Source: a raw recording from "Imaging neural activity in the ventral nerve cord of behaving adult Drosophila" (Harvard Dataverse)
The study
The authors open the dorsal thorax of adult flies, removing flight muscle and part of the gut, to image nerve cord neurons by two-photon microscopy while the tethered fly moves its legs on an air-supported ball.

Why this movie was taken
It is one whole trial of many, collected to learn what Moonwalker Ascending Neurons (MANs), which project from nerve cord to brain, encode. Left: x-z cross-section of the neck connective in a MAN > GCaMP6s, tdTomato female. Cyan is GCaMP6s (calcium), red is tdTomato (activity-independent), white is both; shifts or changes shared by both suggest tissue motion, which is not corrected. A dorsal and a ventral pair are labelled, but spots are not individually identified and left/right is unrecorded. 0.104 µm/px horizontally; depth scale unknown. Right: simultaneous infrared side view; yellow is a computed tint marking movement; black where video is missing (it starts at 0.7 s). 300 frames, 0.727 s apart, 0-217.3 s; each left image averages 2 scans. One behaviour snapshot per frame, so steps and walking direction are not resolved. No air puff was detected; there is no control group.

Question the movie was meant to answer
Does calcium in these axons change during the trial, in which spots, and is any change related to the fly's movements?

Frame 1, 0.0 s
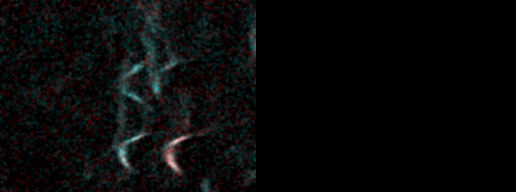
Moonwalker Ascending Neurons carry information from the leg-controlling circuits of the ventral nerve cord up to the brain, and here their axons are cut in cross-section as they run through the neck connective. When such an axon fires, voltage-gated channels admit calcium, which binds GCaMP6s and brightens it. The sensor decays over a second or more, so it reports bouts of firing rather than single spikes. tdTomato ignores calcium, so a GCaMP6s rise without a matching tdTomato rise would suggest activity, whereas a change shared by both would suggest the connective moving as the fly does. The trial asks whether these axons signal the fly's own movements to its brain, and whether the dorsal and ventral pairs differ.

At this moment the axons show only a starting level. Two strong profiles lie side by side, probably one of the pairs, with a fainter, GCaMP6s-dominated group above them. One strong profile carries relatively more GCaMP6s and its neighbour more tdTomato, which could reflect unequal expression as easily as unequal resting calcium. Their bent outlines probably come from optics or motion during the scan, not axon shape. The behaviour video has not begun, so the fly could be resting or moving.

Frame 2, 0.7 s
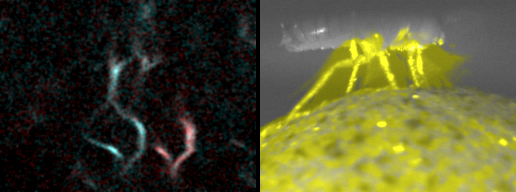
The fly is probably moving its legs and turning the ball now, and its neck connective is being shaken at the same time. In the first behaviour view, the movement tint covers the legs and much of the ball but little of the tethered body. Because this is the first snapshot, the start of the video might inflate the tint, and it cannot show when movement began.

The two strong axon profiles have changed from simple arcs into similar hooked, broken curves, one beside the other. Axons cannot remodel in under a second. A connective swaying sideways while the scan steps through depth would draw each cross-section into such a trace, with both axons carried together. Leg and body muscle contractions probably drive this sway. One profile remains richer in GCaMP6s and its neighbour in tdTomato, so there is no clear calcium rise. The upper group's altered brightness is equally hard to separate from displacement.

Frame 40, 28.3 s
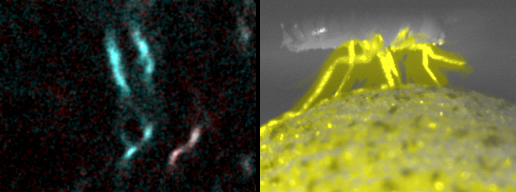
The upper pair of axons has probably fired a bout together, beginning by 26.2 s. Its GCaMP6s now far outshines its tdTomato, whereas at 24.0-25.4 s both profiles were faint and tdTomato-dominated. Sway would carry both fluorophores along, so it cannot easily explain this change in their balance. Calcium probably entered both axons on a shared excitatory drive.

The lower pair behaves less evenly. One axon began rich in GCaMP6s, lost it by 14-24 s until it resembled its neighbour, and surged again only at 28.3 s, about 2 s after the upper pair. The neighbour's GCaMP6s rose before that, roughly doubling relative to tdTomato by 26-28 s, without overtaking it. The imbalance I suggested might be unequal expression was therefore at least partly calcium.

Movement alone does not set this signal. The legs and ball were moving at 10.2, 14.5 and 24.0 s with upper calcium low, and are moving now with it high. As the fly slowed and paused at 18.2-18.9 s the upper pair rose from tdTomato-dominated to about balance, probably a small bout, and it faded after walking resumed. The compact profiles during that pause support motion smear. A particular action or internal state may matter, but snapshots cannot identify it.

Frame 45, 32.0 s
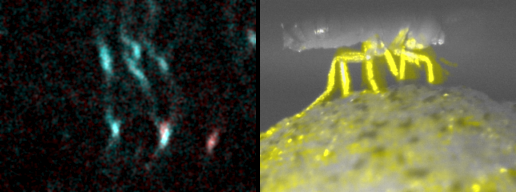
The upper pair's calcium bout probably subsided and then began to return. Its profiles went from strongly GCaMP6s-dominated at 28.3 s to nearly balanced with tdTomato by 30.5-31.3 s, a decay plausible for GCaMP6s once firing slows. At 32.0 s both are GCaMP6s-dominated again, suggesting renewed firing, though one frame is thin evidence. The lower GCaMP6s-rich axon stayed bright throughout, so the pairs are not simply sharing one drive; its neighbour stayed tdTomato-dominated.

The third lower profile now is probably not another axon. The three are evenly spaced by about the distance between the two lower axons, so the connective probably jumped that far between the two averaged scans. The middle, mixed profile would then be the two axons superimposed, not calcium rising in the neighbour. The extra upper streaks fit the same doubling.

The legs kept moving through the decline, while the ball's movement tint weakened by 31.3 s. Upper-pair firing may follow vigour or a particular action, but this remains a guess.

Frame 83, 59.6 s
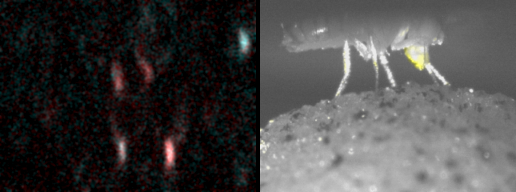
The upper pair's calcium is more often high during movement than it was earlier, but the match is loose, and it is low at the end of this interval. Both axons are near or below balance with tdTomato in the still moment at 36.3 s, become GCaMP6s-dominated as walking resumes, and stay so at 41.4, 50.1 and 55.2 s. At 45.8 s the legs are nearly still but GCaMP6s remains high, perhaps because walking had just stopped and the sensor was still decaying. Walking does not guarantee the signal: at 46.5-48.0 s it sits near balance although the legs are moving, and over 55-58 s it fades from clearly dominant to below tdTomato while the ball still moves at its strongest, before the fly stops at about 58.9 s. This weakens my vigour guess, and the decline begins too early to be put down to stopping.

The lower GCaMP6s-rich axon drops to balance by 48.0 s, recovers briefly around 51.6 s, then drifts back toward balance, so it is less tied to movement. Doubled profiles at 55.2 s support the two-scan explanation.

With the legs planted, the fly is probably extending its proboscis. A GCaMP6s-rich profile at the field's edge is also bright, but whether the two are linked is unknown.

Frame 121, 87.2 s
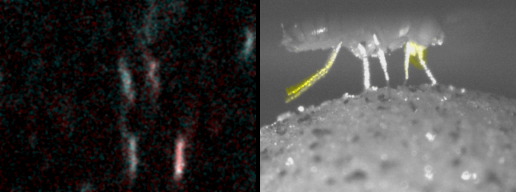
The upper pair probably fired another joint bout, about as strong as the earlier ones, but walking alone did not trigger it. At 64.0 s the legs and ball move, yet both axons stay tdTomato-dominated, so my idea that a general movement state switches them on was too broad. GCaMP6s edges above tdTomato from about 78 s and surges in both at 82.9 s, as the hindlegs swing off the ball. It has fallen by 87.2 s, although a hindleg, perhaps both, is extended backward and moving above a nearly still ball. The start of such a hindleg action might be the relevant event; rubbing or grooming is possible, but one bout cannot establish the link.

The lower axons follow separate courses. The GCaMP6s-rich one is low during walking at 69.0 s, rises by 73.4 s with the fly nearly still, and is strong from 77.8 s, before the upper pair. Its neighbour is then at its lowest, and rises about threefold only at 82.9-85.8 s, nearing balance with tdTomato while the hindleg action runs and its partner begins to fade. Shared motion cannot explain opposite courses, so these axons probably have separate drives that overlap around 83-86 s.

The edge profile is GCaMP6s-rich throughout, which weakens a proboscis link.

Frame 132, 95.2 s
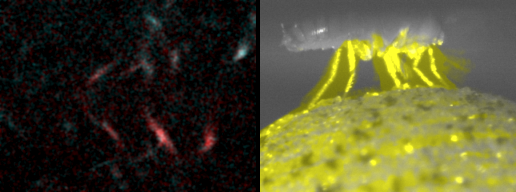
The upper pair probably fired another brief bout as a walking episode ended and hindleg movement took over. Both axons were tdTomato-dominated at 88.7 s and weak early in walking at 90.1 s. GCaMP6s began to recover at 91.6 s with the legs still driving the ball, and dominated at 92.3 and 93.8 s, as the hindlegs swept and then hung behind the fly above a nearly still ball. This repeats the pairing seen at 82.9 s, but because the rise preceded the visible lift, and a hindleg was already extended at 88.7 s with calcium low, leg posture alone cannot be the trigger. A switch between actions is one possibility.

The lower GCaMP6s-rich axon lost its calcium by 90.1 s and stayed tdTomato-dominated through the upper bout, strengthening the case for separate drives.

With vigorous walking now, the upper pair's GCaMP6s is weak again, although strong sway and probably doubled profiles make individual axons hard to follow.

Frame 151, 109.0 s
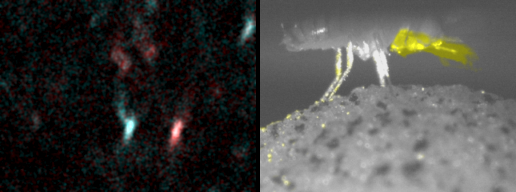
The lower GCaMP6s-rich axon has probably begun an independent bout as walking gives way to limb movement above a still ball. Its calcium had partly recovered by 97.4 s and fluctuated through walking, but was nearly balanced with tdTomato at 106.8 s; now GCaMP6s strongly dominates. Its neighbour remains tdTomato-dominated, so shared motion cannot explain the surge. One axon of the pair is probably driven separately, perhaps by the switch in action.

The upper pair did fire a brief joint bout at 97.4 s, during vigorous walking and without a pause. The balance then shifted toward tdTomato over about 4 s, fitting reduced firing plus sensor decay. It stays low now despite the raised limbs, so limb lifting alone is not sufficient and a walking-to-lifting switch is not required.

The moving limbs are probably the forelegs, possibly grooming: they reach out beneath the head, while the hindlegs that were lifted behind the body at 82.9 and 93.8 s now stay planted. Foreleg and hindleg actions therefore need not engage these axons in the same way.

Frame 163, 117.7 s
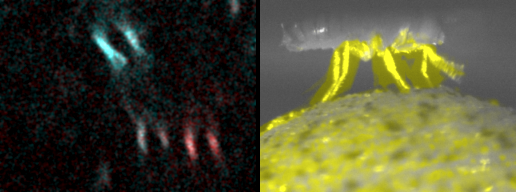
The upper pair probably began a strong joint bout as the fly went from standing to walking. Through limb lifting and then about 3 s of planted legs on a still ball (111.9-114.8 s), both axons stayed tdTomato-dominated. Once the legs drove the ball at 116.3 s, GCaMP6s dominated both, and by 117.7 s it was brighter still with no matching tdTomato rise, so calcium entry fits better than sway. This is the cleanest rest-to-walking transition so far and revives a link to walking or its onset; earlier walking with low calcium (64.0 s) means walking alone is not always enough.

The lower axon's independent bout was brief. GCaMP6s was already falling at 110.5 s, while the limbs still moved, and tdTomato dominated by 113.4 s, as expected from sensor decay. That axon regained a rough balance during walking, a modest rise beside the upper pair's. Its neighbour stayed tdTomato-dominated. The four lower profiles now are probably these two axons doubled by a sideways jump between scans.

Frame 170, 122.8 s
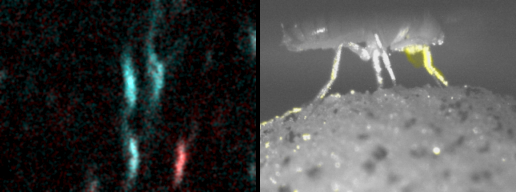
The upper pair probably kept firing throughout the walking episode. Both axons stay GCaMP6s-dominated while the legs drive the ball (117.7-119.2 s) and as it slows (120.6-121.4 s), a span too long to be easily explained as one brief burst fading. This strengthens the link to this walking episode. The ball has been nearly still for only about a second, so the remaining signal could be sensor decay rather than continued firing.

The lower GCaMP6s-rich axon peaks later. It is near balance or modestly raised during walking, then brightens from 121.4 s and is strong at 122.1-122.8 s, when only the probable forelegs still move. Its neighbour stays tdTomato-dominated, arguing against sway. This resembles the surge at 109.0 s, so the axon may signal the end of walking or foreleg action, although this time the upper pair is active too.

The four lower profiles collapse to two by 119.2 s, supporting scan doubling.

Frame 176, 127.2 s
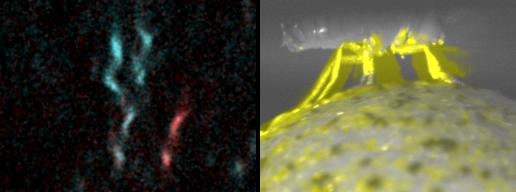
The upper pair probably fell silent during the pause and began firing again as walking resumed, a second rest-to-walking transition like that at 116.3 s. With the legs planted, its GCaMP6s fades from dominant at 122.8 s to nearly balanced with tdTomato at 125.0 s, so the signal left after walking was probably mostly sensor decay. At 125.7 s the legs already drive the ball while both axons remain weak; GCaMP6s dominates again at 126.5 s and now. Calcium therefore follows visible walking here, though sensor lag could hide simultaneous firing. Sway splits the profiles but cannot readily explain the changed balance.

The lower GCaMP6s-rich axon also fades to balance by 124.3 s, then recovers only modestly with walking. Its neighbour stays tdTomato-dominated.

The structure moving beneath the head at 123.5-124.3 s is probably the proboscis, so some movement I assigned to forelegs at 122.8 s may have been proboscis extension. Calcium fell while it moved, so continued proboscis movement does not sustain these signals.

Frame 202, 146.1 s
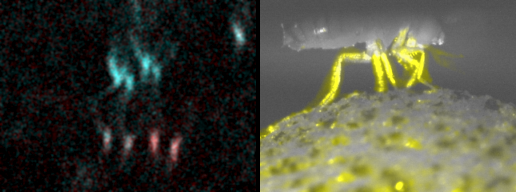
The upper pair probably fell silent during sustained walking, then fired a strong joint bout as the ball slowed. The legs drive the ball from 130.1 to 143.2 s, yet GCaMP6s in both axons fades from weakly dominant at 133.7 s to clearly below tdTomato by 139.5-143.2 s. It dominates both at 146.1 s, with the legs still moving over a slowed ball, so walking neither reliably switches this pair on nor sustains its firing, and the walking link I favoured at 122.8 s was too simple. A change of action or walking direction remains possible, but snapshots cannot show either.

The lower neighbour probably had a sustained calcium rise through this walk, while the upper pair faded. Its GCaMP6s climbs from about a quarter of its tdTomato when walking resumed to about two thirds by 131 s and stays there for more than 10 s, reaching a level like that of 84-87 s, then eases by 146.1 s. Display saturation could exaggerate its bright look at 143.2 s, but the earlier shift was unsaturated and tdTomato did not rise with it. Its partner, after a brief rise near 131 s, stays near balance. The neighbour is therefore responsive too, probably on a drive different from the upper pair's.

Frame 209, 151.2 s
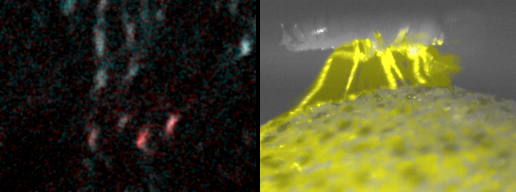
The upper pair probably finished its strong joint bout. Its GCaMP6s stayed dominant through a brief stop at 146.8 s, when only a probable foreleg moved above a still ball, and into renewed walking at 147.5-148.3 s. By 149.7-150.4 s, with the legs planted and almost motionless, it had faded, faster in one axon than the other. That slope fits reduced firing plus sensor decay, perhaps with unequal final activity.

The fly is now walking vigorously, yet both axons are near balance with tdTomato. As at 125.7 s, sensor lag could hide the start of firing, so this onset neither supports nor excludes a walking link.

The lower axons brightened in both fluorophores at 149.7 s and lost it by 150.4 s, too fast for GCaMP6s decay to explain easily; a depth shift or display saturation is likelier than a calcium bout there. Otherwise the neighbour eases back toward tdTomato dominance after its long rise during the earlier walk, and its partner drifts from balance toward tdTomato, so neither lower axon shares the upper pair's bout.

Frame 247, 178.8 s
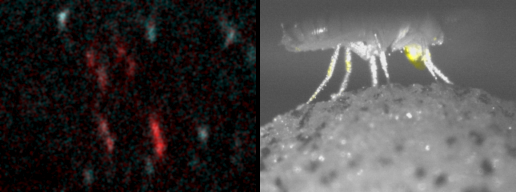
The upper pair of axons probably falls silent and stays at baseline while the fly stands. Near balance during walking at 151.2 s, both are tdTomato-dominated by 155.5 s and at every sampled moment since, with the legs planted on a still ball. This supports an earlier reading: rest favours low firing, even though walking does not guarantee high firing.

The proboscis is probably extending and retracting repeatedly. It moves at 155.5, 160.6, 174.4 and 178.8 s and barely at 165.0 and 169.3 s, and the upper pair follows neither state. Proboscis extension alone is therefore unlikely to drive this pair.

The lower GCaMP6s-rich axon again outlasts the upper pair. It is raised at 155.5 s, weaker but still near balance around 165 s, and tdTomato-leaning by 174.4-178.8 s, perhaps as residual firing subsides. Its neighbour stays tdTomato-dominated.

The axons appear doubled at 174.4 s without stepping, so proboscis or other body muscles may also move the connective. GCaMP6s-rich spots around the axons now were probably shifted into view.

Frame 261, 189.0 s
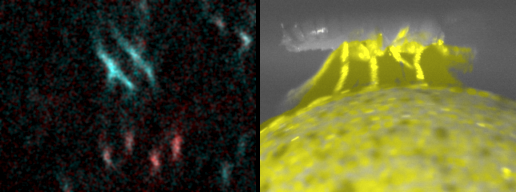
The upper pair probably fired a strong joint bout between 185.3 and 187.5 s, but not when walking began. Both axons stayed tdTomato-dominated as the legs started moving (182.4 s), drove the ball vigorously (183.9 s) and slowed (185.3 s), about 3 s in which sensor lag should not hide strong firing. By 187.5 s GCaMP6s dominated both, although the fly had paused with its legs drawn closer together beneath the body. It still dominates now, as vigorous movement resumes. This weakens the walking-onset link I revived at 116.3 s; stopping, regrouping the legs or changing direction might be the trigger, but it fell between the sampled views.

The lower GCaMP6s-rich axon rose earlier. It was clearly raised at 185.3 s, while the upper pair was low, then moved toward balance and is now tdTomato-leaning. Its neighbour stayed tdTomato-dominated. This order again favours separate drives, with the lower axon perhaps active as walking slows.

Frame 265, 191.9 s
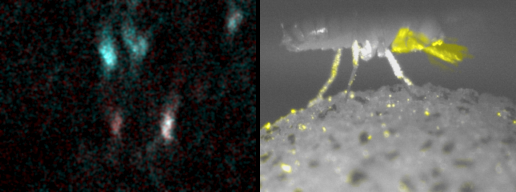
The lower neighbour, usually tdTomato-dominated, has probably begun a bout as walking gives way to foreleg action. Its GCaMP6s was well below tdTomato at 189.0-189.7 s, moved toward balance at 190.4-191.1 s while the fly still stepped, and is now bright and roughly matches tdTomato. Its partner, the axon that is usually GCaMP6s-rich, goes the other way and is now dim and tdTomato-dominated, so shared sway is a poor explanation. At 109.0 s it was that partner that surged, in a similar scene: probable forelegs, perhaps grooming, moving above a nearly still ball while the other visible legs stayed planted. The two axons may therefore report different versions of the action, perhaps movements of different legs, but this is a guess. The rise began before the foreleg action was visible, so slowing or preparing to switch fits better than foreleg contact alone.

The upper pair probably kept firing through the walk. GCaMP6s has led tdTomato in both axons since 187.5 s, too long to be easily explained by one brief burst decaying, though one axon is now clearly weaker. Its bout began before the neighbour's, again suggesting separate drives. The third upper profile and lower streaks at 191.1 s probably reflect the connective jerking sideways, not extra axons.

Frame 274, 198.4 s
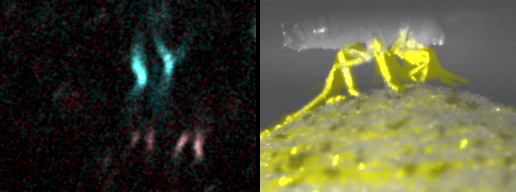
The upper pair probably fell silent during foreleg action, then fired a strong joint bout as the fly returned to walking. While the probable forelegs moved over a still ball, GCaMP6s in both axons declined steadily to near balance with tdTomato by 194.8 s, as expected from reduced firing plus sensor decay. By 196.2 s the legs drive the ball vigorously and GCaMP6s leads again; it climbs through 197.7 s and remains strong now, with tdTomato not rising to match. This resembles the transitions at 116.3 and 126.5 s. Because the walk at 182.4 s began without a rise, a particular kind of walking, perhaps its direction, might matter more than onset itself.

The lower neighbour's bout lasted through the foreleg action. Its GCaMP6s nearly matched tdTomato to 193.3 s and had declined only a little by 195.5 s, as walking resumed; it then leaned toward tdTomato. Its partner was strongly tdTomato-dominated throughout, the opposite of 109.0 s, and regained some GCaMP6s only with walking, near 197.7 s. Foreleg movement as such therefore does not set either axon's calcium. Both lean toward tdTomato now, at the height of the upper surge, again favouring separate drives; their doubled profiles probably reflect connective sway.

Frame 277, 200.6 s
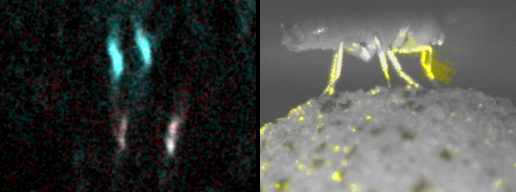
The upper pair probably kept firing through this walk and up to the stop. GCaMP6s has dominated both axons since 196.2 s, more than 4 s, and tdTomato has not risen to match. The axon that looked weaker at 198.4 s is now about as bright as its partner, so calcium was probably still entering both until very recently. The ball slows at 199.1 s, moves again at 199.9 s and is nearly still now, with mainly one probable foreleg moving, and the signal follows none of these steps. Having just stopped, the fly gives no way yet to tell continued firing from sensor decay.

The dimmer, multiplied profiles at 199.9 s are probably the same axons split between two scans by sway, rather than a lapse in firing, because GCaMP6s still dominates them.

The lower neighbour, the axon that brightened during the foreleg action at 191.9 s, is again close to balance with tdTomato, while its partner stays tdTomato-leaning. This could be calcium entry as walking ends and a foreleg moves; steadier tissue brightens both fluorophores but should not shift their balance in one axon more than the other.

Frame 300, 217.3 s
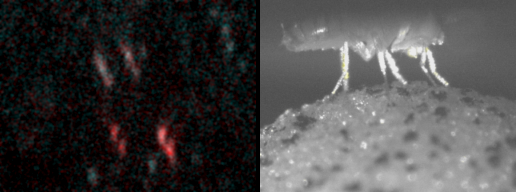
The upper pair probably fell silent after the stop, fired one more joint bout as the fly walked, and ended the trial quiet. Its GCaMP6s was still above tdTomato but weaker by 203.5 s and below it by 206.4 s, with the legs planted, so what remained after the earlier walk was probably mostly sensor decay. It led again at 209.3 s as the legs drove the ball, strengthened by 211.5 s, weakened once the legs stopped (214.4 s), and is now near or below tdTomato. This is another clean rest-walk-rest cycle, though the walks without calcium still argue against a simple walking signal.

The lower neighbour probably had its clearest bout at 201-204 s, GCaMP6s matching tdTomato around the end of walking; its partner reached balance too, and both returned to tdTomato dominance by about 207 s. In the last walk the two took turns: the usually GCaMP6s-rich axon led tdTomato near 210-211 s while the legs drove the ball, then fell as the neighbour rose almost to balance at 213-214 s, when the fly stopped. The lower axons therefore probably carry signals different from each other as well as from the upper pair.

Whether walking direction explains the upper pair's selectivity remains open; in other work MANs appear to inhibit forward and facilitate backward walking (PMC7047666).

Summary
Moonwalker Ascending Neurons carry signals from nerve cord to brain. When their axons fire, calcium enters and GCaMP6s rises relative to tdTomato, outlasting firing by a second or more. The upper pair of axons probably fired repeated joint bouts (about 26-35, 38-56, 82-86, 116-130, 145-150, 187-194, 196-205 and 209-215 s, with weaker ones near 92 and 97 s) and stayed quiet during prolonged standing (155-182 s). Some bouts followed cycles of rest, walking and rest (116-125 and 206-217 s), yet other walks began or continued with little calcium (64.0, 139-143 and 182-185 s), and one bout was strong during a pause (187.5 s). The two lower axons had separate bouts. One was strong at 28-35, 77-86, 109.0, 122.8 and 185 s; the other, usually tdTomato-dominated, rose at 26-30, 84-87, 131-144, 190-195, 201-204 and 213 s. The fly alternated between walking, standing, foreleg and hindleg movements that were perhaps grooming, and probable proboscis extension. The whole connective swayed as the fly moved, bending or doubling the axon profiles.

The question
The movie answers partly. Calcium very probably changed in both upper and both lower axons, because GCaMP6s changed relative to tdTomato in each. At 122.8 s the upper pair is GCaMP6s-dominated; at 217.3 s it is near or below tdTomato. At 189.0 s the upper pair is bright while the lower pair leans toward tdTomato, and at 191.9 s one lower axon brightens while its partner dims, so shared sway is a poor explanation. In the second lower axon GCaMP6s went from about a fifth of tdTomato during long standing to about equal at 201-204 s.

The link to movement is real but loose. The upper pair's GCaMP6s rose over the seconds after 10 of 15 walking onsets, more than expected by chance in this trial, and usually fell after stops. Yet in about half of the walking frames it was still below tdTomato, and neither limb lifting nor proboscis movement predicts it. One uncorrected trial, with sparse snapshots, cannot establish what these axons encode or assign spots to dorsal and ventral types.

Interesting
1. The upper axons usually rise and fall together. They could share input or be coupled, perhaps broadcasting one behavioural state to the brain. I am fairly confident of the synchrony, not its cause. Faster paired recordings, then silencing one cell, would test coupling.

2. The two lower axons are nearly uncorrelated and swap roles. As walking gave way to foreleg movement, one surged at 109.0 s and the other at 191.9 s. They could report different legs or sides of the body, or different actions. Confidence is moderate for their independence, low for the meaning; tracking each leg with high-speed video over many trials would test it.

3. The axon that began GCaMP6s-rich (0.0 s) still had a bout near 210 s, but its level was low during the foreleg action at 192-195 s and at the end, while its neighbour was often raised after 190 s. The balance between them may follow a slow internal state or adaptation, but irregular bouts, depth drift or bleaching could mimic it. Confidence is low. Longer motion-corrected recordings, with hunger or arousal varied and a GFP control in place of GCaMP6s, would help separate these.

